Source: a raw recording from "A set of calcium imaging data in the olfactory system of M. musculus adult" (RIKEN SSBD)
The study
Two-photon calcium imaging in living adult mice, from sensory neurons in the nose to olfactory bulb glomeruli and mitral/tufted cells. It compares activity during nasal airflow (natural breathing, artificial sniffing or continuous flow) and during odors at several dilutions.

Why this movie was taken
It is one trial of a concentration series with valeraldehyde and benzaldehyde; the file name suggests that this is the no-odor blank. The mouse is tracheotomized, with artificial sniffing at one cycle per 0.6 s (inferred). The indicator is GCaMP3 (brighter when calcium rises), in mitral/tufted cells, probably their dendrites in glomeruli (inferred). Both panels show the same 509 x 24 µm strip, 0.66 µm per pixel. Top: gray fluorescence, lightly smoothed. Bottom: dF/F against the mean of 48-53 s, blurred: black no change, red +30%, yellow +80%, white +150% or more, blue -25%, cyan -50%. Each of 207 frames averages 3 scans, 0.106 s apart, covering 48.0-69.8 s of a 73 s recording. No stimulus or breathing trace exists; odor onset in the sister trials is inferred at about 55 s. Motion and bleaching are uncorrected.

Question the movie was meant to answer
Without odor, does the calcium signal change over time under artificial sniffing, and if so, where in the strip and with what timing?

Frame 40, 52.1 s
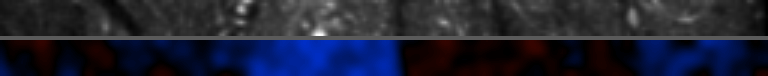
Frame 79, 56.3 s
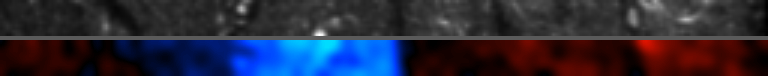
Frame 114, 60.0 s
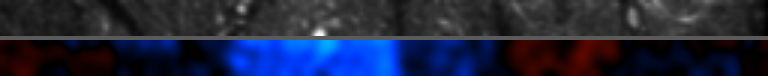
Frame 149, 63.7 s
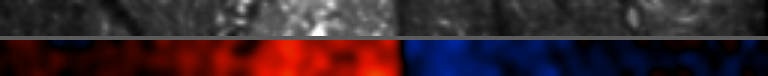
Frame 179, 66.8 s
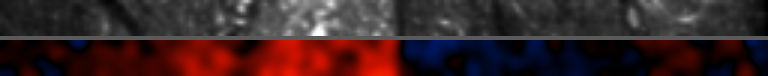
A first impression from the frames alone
Apparent no-odor trial contains a deep, glomerulus-bounded suppression lasting about ten sniff cycles. Seen: after a normal peak at 54.8 s the central dendrites skip the next rise and fall to about 33% below their mean (locally near 45%), staying low until about 61.2 s. The other domains keep cycling. The episode of about 6.0 s equals about ten 0.60 s cycles. The step times match those noted for the sister odor trials (55.2 s, then 61.3-61.7 s), yet those trials first excite this domain. Inference: the blank is probably a delivered event, such as a valve, solvent or flow change. It may remove a drive present in the carrier air (pressure or background odor) rather than add an inhibitory odor. Lateral inhibition is the main alternative.

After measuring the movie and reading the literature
A "no-odor" trial silences one smell glomerulus
In one mouse-brain recording labelled as having no odor, one smell-processing unit abruptly went quiet for six seconds while others did not, at about the times when signals changed in four odor trials, so the blank trial probably still changed the air reaching the nose.

What cannot be tested comes first. There is one blank trial from one mouse, no flow or odor log, and no image of the sensory input. The suppression is measured; its cause is not.

During artificial sniffing with no odor, several domains in this strip rise and fall at 1.67 Hz. At about 55.2 s the central domain (C) misses its next rise. Its level falls to about 46% below baseline and its sniff-locked amplitude from 18 to 0.9 points. Ten of ten cycles are low, 30 of 30 sub-blocks of C fall, and 0 of 55 pre-event cycles in five movies look like this. Tissue landmarks stay fixed within 0.3 pixel. Frame averaging and the dF/F baseline cannot produce it, since it is plain in the gray panel. The excerpt starts at 48 s, so earlier events are unseen.

The description needs three amendments. The rhythm begins to return from about 57.6 s. The loss ends sharply at the right-hand gap but grades leftward into B, which also loses most of its rhythm. C and B then overshoot to about +60% and decay over 5-6 s. D cycles unchanged, E and F rise, and A shows a brief peak.

C is first excited in four of four odor trials, so the suppression itself does not repeat. The timing does: onsets fall at 55.09-55.41 s in 20 of 24 odor domain-trials and at 55.20-55.62 s in five of six blank domains. Large offset steps occur in 14 of 24 odor domain-trials and three of six blank domains, between 61.2 and 62.1 s. I infer that this blank was a delivered valve event (about 0.9).

What the valve changed is undecided. Continued cycling in D argues against a stopped sniff, but not against a small flow step (0.17). Removal of background odor (0.36) fits the joint loss of level and rhythm and the rebound. Against it stand excitation in A, E and F and recovery during the event. C falls before A and F rise, but it leads them in all four odor trials too, so the order does not help. Solvent or residual odor with inhibition (0.36) fits the excitation; the pattern resembles none of the four odor trials. Selective suppression also occurs in odor trials, for example F in benzaldehyde 1:900.

The nearest paper opened, PMC8059884, reports suppressed mitral/tufted glomeruli, usually with reduced glutamate input, and occasional glutamate decreases on inhaling clean air. What is left is one instance in a file labelled blank: a caution about no-odor controls, not a new mechanism. The source paper could not be read.

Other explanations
1. Residual odor or solvent plus lateral/feedforward inhibition (about 0.36; b above). For: three domains are excited; true odor trials also show strong selective suppression with rhythm loss (Bz 1:900 F amplitude 8.6 to 0.7). Against: the blank pattern resembles none of four odor trials (r 0.07-0.26 whole event, -0.07 to 0.22 early; only six domains); no visible domain rises before C falls, although a source outside this 24 µm strip could.

2. Flow or pressure step acting on mechanosensitive input (about 0.17). For: airflow entrains some rat mitral/tufted cells (PMC3027679); a step could affect only some receptors. Against: D keeps rate and amplitude; E and F cycle more strongly. This excludes a stop in sniffing, not a small step.

3. Mislabelled file or another odor (about 0.08). For: it looks like an odor response. Against: no match to the four dilutions opened; the rest were not opened.

4. Spontaneous or brain-state event (about 0.02). Against: timing of both edges; opposite signs; 0 of 55 pre-event C cycles. Limit: only 7 s of baseline per movie.

5. Motion, focus, bleaching, smoothing or excerpting (about 0.01). Against: stable landmarks, 30 of 30 sub-blocks, reversible steps, opposite signs. Axial shift was judged only from landmark stability.

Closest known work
Nearest, PMC8059884 (opened): glutamate and calcium imaging on mitral/tufted tufts, partly with artificial inhalation. Same: suppressive calcium responses in single glomeruli (17% of significant responses anesthetized; suppressive components in 21% of responses counted awake); the abstract says they are nearly always accompanied by glutamate suppression; occasional glutamate decreases on inhaling, attributed to clean air; clean air was passed over the nostrils to avoid extraneous odor. Differs: odor trials. Left as new: one instance of such suppression, with rebound, in a file labelled blank.

PMC11908152 (opened): mitral/tufted glomeruli suppressed at some concentrations and excited at others; model with intra- and interglomerular inhibition. Differs: awake, odor-evoked.

PMC3027679 (opened): rat, airflow entrains mitral/tufted cells; flow changes alter some spontaneous activity. Differs: electrical recording, no glomerular map.

PMC3578271 (opened): OFF and inhibited juxtaglomerular cells. Differs: odor stimuli, other cells.

PMC7335155 (opened): antagonism in sensory neurons; blanks used as noise distribution. Differs: sensory neurons, mixtures.

PMC6474342 (Economo 2016, selective inhibition among glomeruli): tried, not in the open collection.

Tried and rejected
Motion, clipping, duplicate frames: none explains it. Sniff stop: rejected by D. Weak version of a sister odor: no match. C-before-A/F order as evidence for removal: dropped, because the same order holds in 4 of 4 odor trials. Edge detector alone: too permissive, with 22 false edges in 120 event-free windows, all at most 17 points, so only larger offset steps were counted; 10 of 24 odor domain-trials and 3 of 6 blank domains fail that. Earlier wording that nearly all odor onsets lie at 55.1-55.5 s was narrowed to 20 of 24 at 55.09-55.41 s. The gap pixels right of C also dim (ratio 0.69), so some C light spills into the edge. Val 1:100 registration failed during its response (shifts up to 132 px) and was not used. Landmark offsets (blank 0, others -9 to -21 px) put the blank at one end of the drift, but not whether first or last, so carry-over is unsettled. A check failed for a missing module.

